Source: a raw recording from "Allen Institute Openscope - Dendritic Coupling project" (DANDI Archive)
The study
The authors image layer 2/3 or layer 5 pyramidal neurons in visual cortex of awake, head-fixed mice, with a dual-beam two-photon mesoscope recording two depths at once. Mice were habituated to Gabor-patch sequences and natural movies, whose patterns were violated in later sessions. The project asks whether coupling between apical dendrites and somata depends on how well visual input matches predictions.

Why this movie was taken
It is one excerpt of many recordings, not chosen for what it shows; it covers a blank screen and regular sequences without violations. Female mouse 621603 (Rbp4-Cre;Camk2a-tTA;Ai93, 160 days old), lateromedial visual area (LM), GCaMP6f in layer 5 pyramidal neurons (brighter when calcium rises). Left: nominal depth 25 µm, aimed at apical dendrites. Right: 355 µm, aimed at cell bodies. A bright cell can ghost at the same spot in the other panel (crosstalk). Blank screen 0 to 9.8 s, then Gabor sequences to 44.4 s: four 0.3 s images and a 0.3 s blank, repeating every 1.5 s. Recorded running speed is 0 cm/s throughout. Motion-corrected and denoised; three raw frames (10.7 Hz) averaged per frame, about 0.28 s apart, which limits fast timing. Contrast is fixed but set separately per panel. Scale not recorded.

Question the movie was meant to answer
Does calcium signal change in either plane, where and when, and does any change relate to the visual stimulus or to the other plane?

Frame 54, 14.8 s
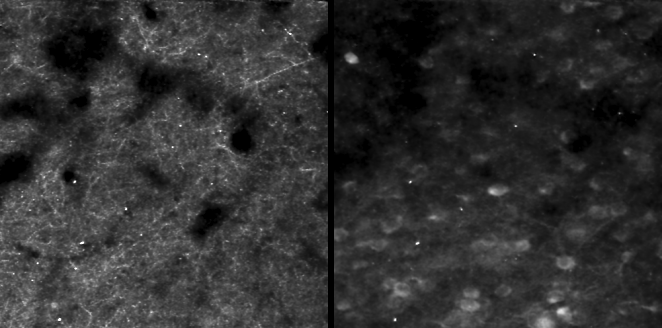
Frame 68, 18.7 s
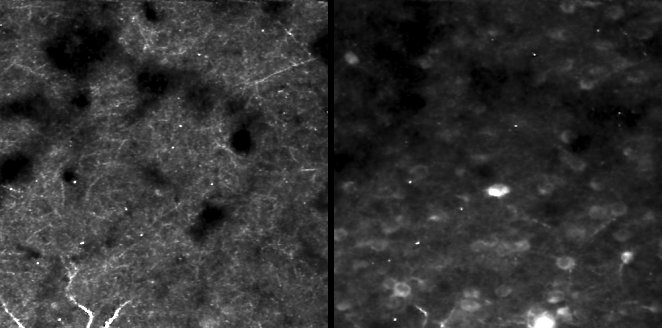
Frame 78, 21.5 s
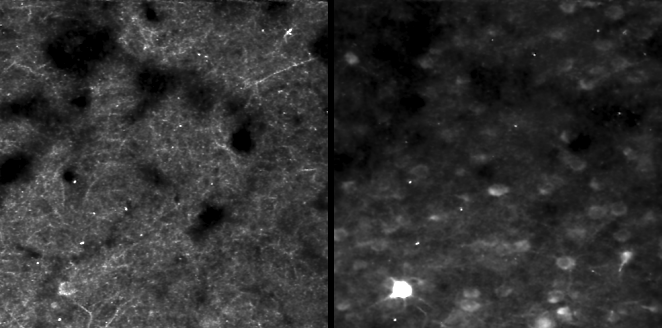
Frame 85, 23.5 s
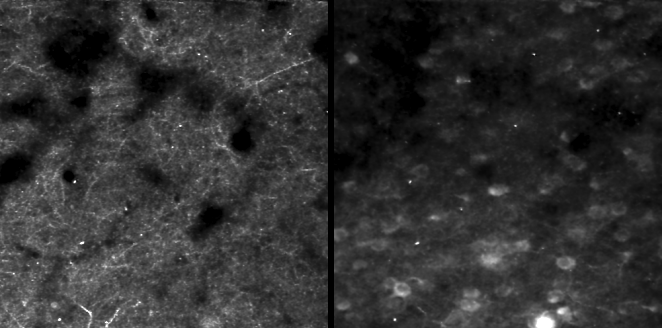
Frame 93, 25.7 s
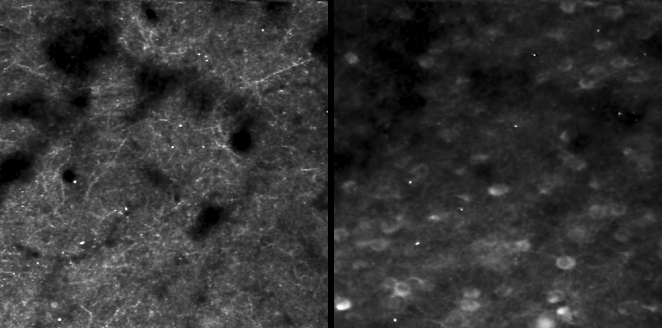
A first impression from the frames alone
Apparently thresholded soma-tuft coupling: strong events reach the tuft, weaker ones do not. Seen: the branches flare with the cell at 18.7 and 22.9 s, but not at 14.0 or 31.0 s; they look faintly visible around 16.5 to 17.6 s, while the cell is moderately raised. Known: bursts can trigger dendritic calcium spikes, and weaker firing can fade before the tuft. Inference: if this is one neuron, tuft calcium grows steeply with somatic calcium, which is the conditional coupling the project seeks. The threshold was crossed in different parts of the sequence, so it does not appear set by image identity.

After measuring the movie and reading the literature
Only some of a neuron's events reach its tuft
In one mouse visual-cortex neuron filmed at two depths at once on two days, three of nine clear calcium events in the cell body came with a flash in branches near the brain surface that are probably its own, while five others, three of them about half the largest size, left those branches dark.

A layer 5 neuron can fire without its distal tuft joining in. One soma-branch pair in this movie appears to do so. Three decisive tests could not be run: no z-stack, no undenoised movie and no full session. The proposed amplitude threshold has measurements against it.

On two days this blurred lower-edge cell had nine clear calcium events. Three came with a full flare of the converging superficial branches, one with a weak bump, and five with none. The telling failures are three events of 0.46, 0.57 and 0.52 of that day's largest, with tuft signal at the null level. If the tuft followed the soma in proportion, each should have given about half a flare; at 14.0 s the measured value was 0.009 to 0.011, and injected flares of 0.05 to 0.44 were recovered. Clipping shrinks the flares and cannot explain this. The second day, eight days later, is almost free of clipping and shows one flare in three events.

Are soma and branches one cell? Their changes correlate at 0.70 and 0.74, above all 151 time shifts on each day. After aligning the days, this cell and the branch's own ghost are the only deep sites that correlate well with the branches on both. That supports a single neuron, but the branches leave the lower edge and no trunk is traced.

What does not fit a somatic threshold: the soma's faint, unclipped ghost rises as much in the failed 14.0 s event as in the 18.7 s flare, though it is noisy, and the smaller 17.3 s event carries more tuft signal than the 14.0 s one. A gate set by tuft input or inhibition is as likely. The near dendrites lit fully in the failure at 14.0 s, but in the two later failures weakly and not clearly, so that control holds on one day. Timing does not decide, because thin dendrites also lead the soma when the tuft fails.

Processing matters. The faint branches at 16.5 to 17.6 s are mostly a pedestal that precedes bright superficial events in all six movies by about ten frames. I infer leakage by the denoiser. It could hide a few per cent of a flare, hardly half of one; three-frame averaging limits timing, and a 44 s excerpt gives few events.

The record reports no such result. The kind is known: Francioni et al. (PMC6974354) found in V1 that about 40% of somatic events attenuate before the tuft, including some large ones. What remains new is a simultaneous two-plane LM example, seen again in the same pair. Other movies give suggestive pairs and two exceptions.

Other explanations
1. Display saturation makes proportional coupling look conditional: rejected, about 0.03.
2. Different parent cells driven together: about 0.15. The time-shift and two-day parent tests went against it; a parent beyond the lower edge is not excluded.
3. Two overlapping cells at the blurred spot, one with the tuft: about 0.07. Against: footprints r 0.96; the same near dendrites light in the failed and flare events on day 160, weakly or not on day 168.
4. Denoiser removed the tuft response in failures: about 0.05 for about half a flare; a few per cent could be lost. Needs raw data.
5. Optical crosstalk: ghosts appear at the source's own spot, and soma and branches lie apart, so it does not make the pairing.
6. Gate set by tuft input or local inhibition instead of somatic firing strength: as likely as an amplitude threshold, and favoured by the ghost readout and the 17.3 s event. Timing does not decide: the tuft leads the soma (86% against 61% of its rise in the first flare frame), but near dendrites also lead at 14.0 s.

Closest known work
PMC6974354 (opened), Francioni et al. 2019, V1 L5, GCaMP6s, soma-trunk-tuft: nearest. Same: about 40% of somatic events attenuate before the tuft depending on amplitude and distance, almost all tuft events appear in the soma, and some large somatic events fail (Fig. 3B-C captions and Videos 1-2 describe this kind of event); ex vivo, distal signals need more than 50 Hz somatic firing. Differs: V1 not LM, semi-simultaneous planes, GCaMP6s. Left as new: one LM pair imaged simultaneously at both depths and seen again 8 days later. It cites Beaulieu-Laroche et al. 2019 (not opened), high symmetric coupling with GCaMP6f.
PMC10192216 (opened, keyword read): OpenScope soma and apical data over days; nothing returned on coupling within a cell.
PMC13537764 (opened, keyword read): frontal L5 tuft versus soma; only references returned.
PMC10244179 (search hit only): LM feedback engages active dendrites in V1.

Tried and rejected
Tuft build-up or priming before a flare: rejected as mostly a pedestal of about ten displayed frames, present in the superficial plane of all six movies; two searches aimed at DeepInterpolation and one on temporal leakage returned no matching method paper, and the record does not name the denoiser. Tuft-first initiation: not separable from kinetics. Near dendrites as a positive control on both days: holds on day 160 only. Tuft-only events on day 168 (mask rises at frames 72, 100 and 104): the pattern does not match the branches, r -0.03 to 0.03, so neighbouring structures. Pairing all cells by correlation: dominated by single events and crosstalk; the stricter version missed the edge cell. rec_15983720 is another area and does not register.

